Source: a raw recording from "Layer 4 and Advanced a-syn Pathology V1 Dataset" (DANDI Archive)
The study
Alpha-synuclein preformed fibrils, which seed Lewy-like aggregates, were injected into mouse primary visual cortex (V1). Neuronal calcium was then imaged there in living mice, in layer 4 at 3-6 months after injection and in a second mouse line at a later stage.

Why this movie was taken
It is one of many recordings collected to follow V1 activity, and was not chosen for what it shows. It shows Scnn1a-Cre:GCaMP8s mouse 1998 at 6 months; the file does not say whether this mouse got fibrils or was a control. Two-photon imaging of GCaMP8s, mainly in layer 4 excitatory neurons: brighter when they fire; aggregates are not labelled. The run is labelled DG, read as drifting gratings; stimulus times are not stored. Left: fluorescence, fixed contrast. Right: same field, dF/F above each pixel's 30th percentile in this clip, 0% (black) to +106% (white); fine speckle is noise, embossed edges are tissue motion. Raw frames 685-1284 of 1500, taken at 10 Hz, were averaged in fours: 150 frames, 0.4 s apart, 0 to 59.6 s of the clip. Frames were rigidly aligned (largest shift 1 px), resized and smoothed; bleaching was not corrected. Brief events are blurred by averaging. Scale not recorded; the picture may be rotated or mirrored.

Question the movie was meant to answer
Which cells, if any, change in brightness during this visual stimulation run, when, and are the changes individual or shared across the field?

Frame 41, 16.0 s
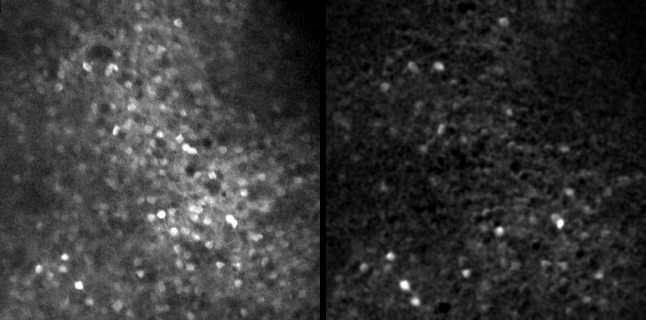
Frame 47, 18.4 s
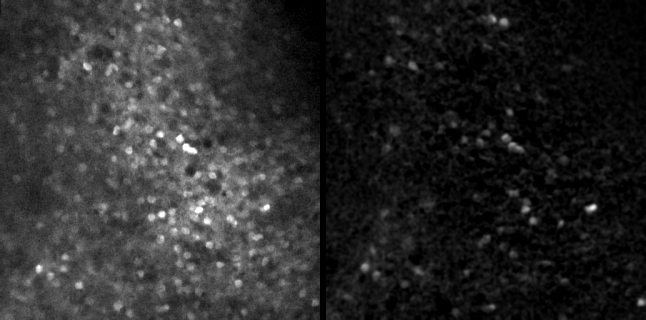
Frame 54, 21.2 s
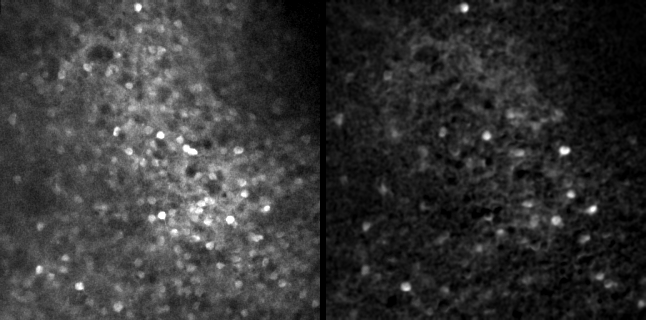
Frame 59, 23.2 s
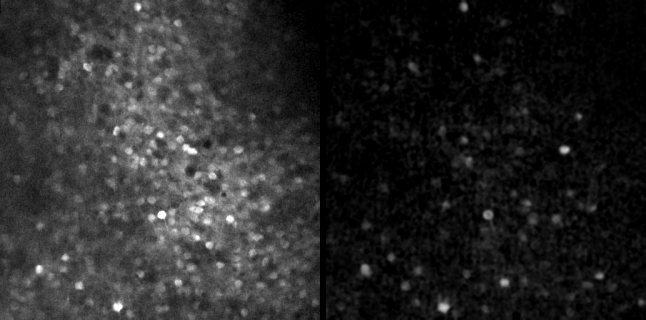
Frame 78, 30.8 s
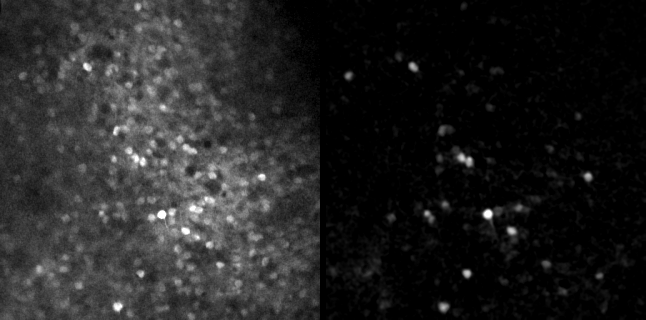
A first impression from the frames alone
Partly matching sets of neurons return about 24 s (six cycles) apart. Three pairs of moments share cells at the same positions. At 13.6 and 37.2 s the central-band cell, the neuron right of the band and a lower-right cell are active. At 18.4 and 42.4 s the right-margin neuron is among the strongest. At 30.4 and 54.4 s the left-hand neuron beside the upper gap, the far-left neuron and a lower-left haze return together. All three gaps are about 24 s, or six 4 s cycles. A repeating six-stimulus order, or gratings sharing an orientation, would produce this. The match is partial and picked by eye: 21.2 versus 45.6 s and 25.2 versus 49.2 s do not match well, and some of these cells also fire in other cycles. If it holds, stimulus identity could be partly recovered although the log is missing.

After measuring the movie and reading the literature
Some neurons recur 24 s apart; pattern unproven
In a mouse visual cortex movie a few nerve cells light up again about 24 seconds later, but across 321 cells the 24-second match is weak and depends on how it is measured, so it does not show that the same picture was repeated.

The decisive test, comparison with the stimulus log, cannot be run, and the clip holds only 15 cycles, so nine pairs six cycles apart. With those limits, the claim kept is narrow: some layer 4 cells recur about 24 s apart. The claim that the population repeats every six cycles is unproven.

Layer 4 cells should answer again when a grating returns. A 4 s rhythm is present in this run, and the spontaneous run has no 4 s spectral peak. Of seven named sites, two, the right-margin cell and the cell beside the upper gap, have the claimed cycles as their two strongest. The far-left cell is close. The three cells chosen at 13.6 s and the lower-left haze are not: their claimed partner cycle is weaker than others.

Across 321 cells, the three named pairs rank 18th, 14th and 33rd of 105; another measure puts the first pair second. As a group they exceed random triples only marginally, p = 0.046 to 0.098, before allowing for selection by eye. The six unpicked pairs do not, p = 0.20 to 0.63.

Evidence against my reading must be set beside this. In the most active third of cells lag 6 gives p = 0.01. Sixteen of 105 cells have their two strongest cycles six apart, 8.9 expected. Pooled over five grating runs, lag 6 gives p = 0.0011 and 0.0086 in two measures, yet 0.25 and 0.58 in two others. Only one of the four other grating runs, other2, reaches p < 0.05 alone, and the spontaneous run is borderline in one measure. Regressing the mean signal leaves the excess, but removing the first shared component abolishes it in this movie.

Processing could contribute. Averaging four frames cannot make a 24 s match. Excerpting leaves few pairs, and subtracting the pre-cycle level lowers short-lag similarity and so lifts middle lags; the excess appears only in the subtracting measures. A simulated 10% carry-over is detected 73% of the time, so a strong repeat would have been seen, but a weak one is not excluded. Low similarity at lag 12 does not decide, since the expected value is 0.02 +- 0.07.

Inference: irregular, overlapping re-use of cells, as broad layer 4 tuning predicts, with matches picked by eye. This is about 55% likely. A repeating or opposite-direction order remains at about 30%. Cause is untested, and nothing here bears on fibrils, since treatment is unrecorded. No source paper was found. The nearest paper opened, PMC8397766, shows an ordered 12-direction sequence and reliable V1 repeats, so nothing biological is new. All 1500 frames and the log would settle it.

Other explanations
1. Opposite directions of the same orientation six cycles apart in an ordered 12-direction sequence. For: lag 6 leads in main and other2 and in the pooled DG runs in two measures; such an ordered sequence is used in another V1 study (PMC8397766). Against: two other measures show nothing; other6 shows no excess; the spontaneous run is borderline in one measure; pooled contrast drops to z about 0.5 after removing the first shared component, which may itself carry stimulus signal. Lag 12 is low (main -0.17, 0.06, 0.01), but at this signal size the expected value is 0.02 +- 0.07, so it does not decide. About 20%.
2. Fixed six-stimulus order. For: period-6 template p = 0.054 main, 0.005 other2 (uncorrected). Against: 0.27-0.37 in the other three DG runs; two main lag-6 pairs at -0.20 and -0.19. About 10%.
3. Shared arousal or motion alone. For: removing the first component abolishes the main effect. Against: regressing the mean signal does not; the right-margin cell is individually selective. About 13%.
4. Measurement bias: subtracting the pre-cycle level lowers short-lag similarity through slow decay and so lifts middle lags relative to a shuffled null. For: the excess is in the two subtracting measures and not in rise or deconvolution, and lag 1 is -0.16 in main. Against: contrast with neighbouring lags keeps z 2.4 in one measure. It may add to any of the above.
5. Splice or drift: no identical frames (smallest difference 3.19), largest shift 1 px. Under 2%.

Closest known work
Nearest: PMC8397766 (passages read): mouse V1 two-photon, 12 gratings in order at 30 degree steps, 2 s on and 4 s off, reliability across repeats. Same: cells answer again when a grating returns. Differs: known log, 6 s trials, lag-12 repeat. Left as new: nothing biological; at most a hint of stimulus order in this dataset.
PMC4040453 (passages read): template matching of V1 population responses to grating direction. Same: identity read from population similarity. Differs: labelled trials, eight directions.
PMC7092962 (passages read): about 90% of mouse layer 4 cells respond to gratings, with broader tuning than superficial layer 2/3. Makes overlapping active sets expected. Differs: no order inference.
PMC8643497 (passages read): striatal fibril seeding and two-photon imaging of somatosensory cortex. Same: disease model. Differs: area, layer, no gratings.

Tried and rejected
First named-cell traces used a wrong vertical offset; a check replaces them. Mean dF/F per cycle is dominated by slow decay between neighbouring cycles. Deconvolution and rise measures show lag-1 similarity, mainly in other6 and the spontaneous run. Linking the other two runs of this mouse to this field failed (image correlation 0.07, 0.075), so same-cell comparison across runs was not possible. Scanning fixed-order periods 3-10 gave scattered p < 0.05 at periods 3, 5, 6, 8, 9 and 10 across movies, including period 8 in the spontaneous run. My earlier argument that low lag 12 excludes a repeating order was withdrawn after simulation.

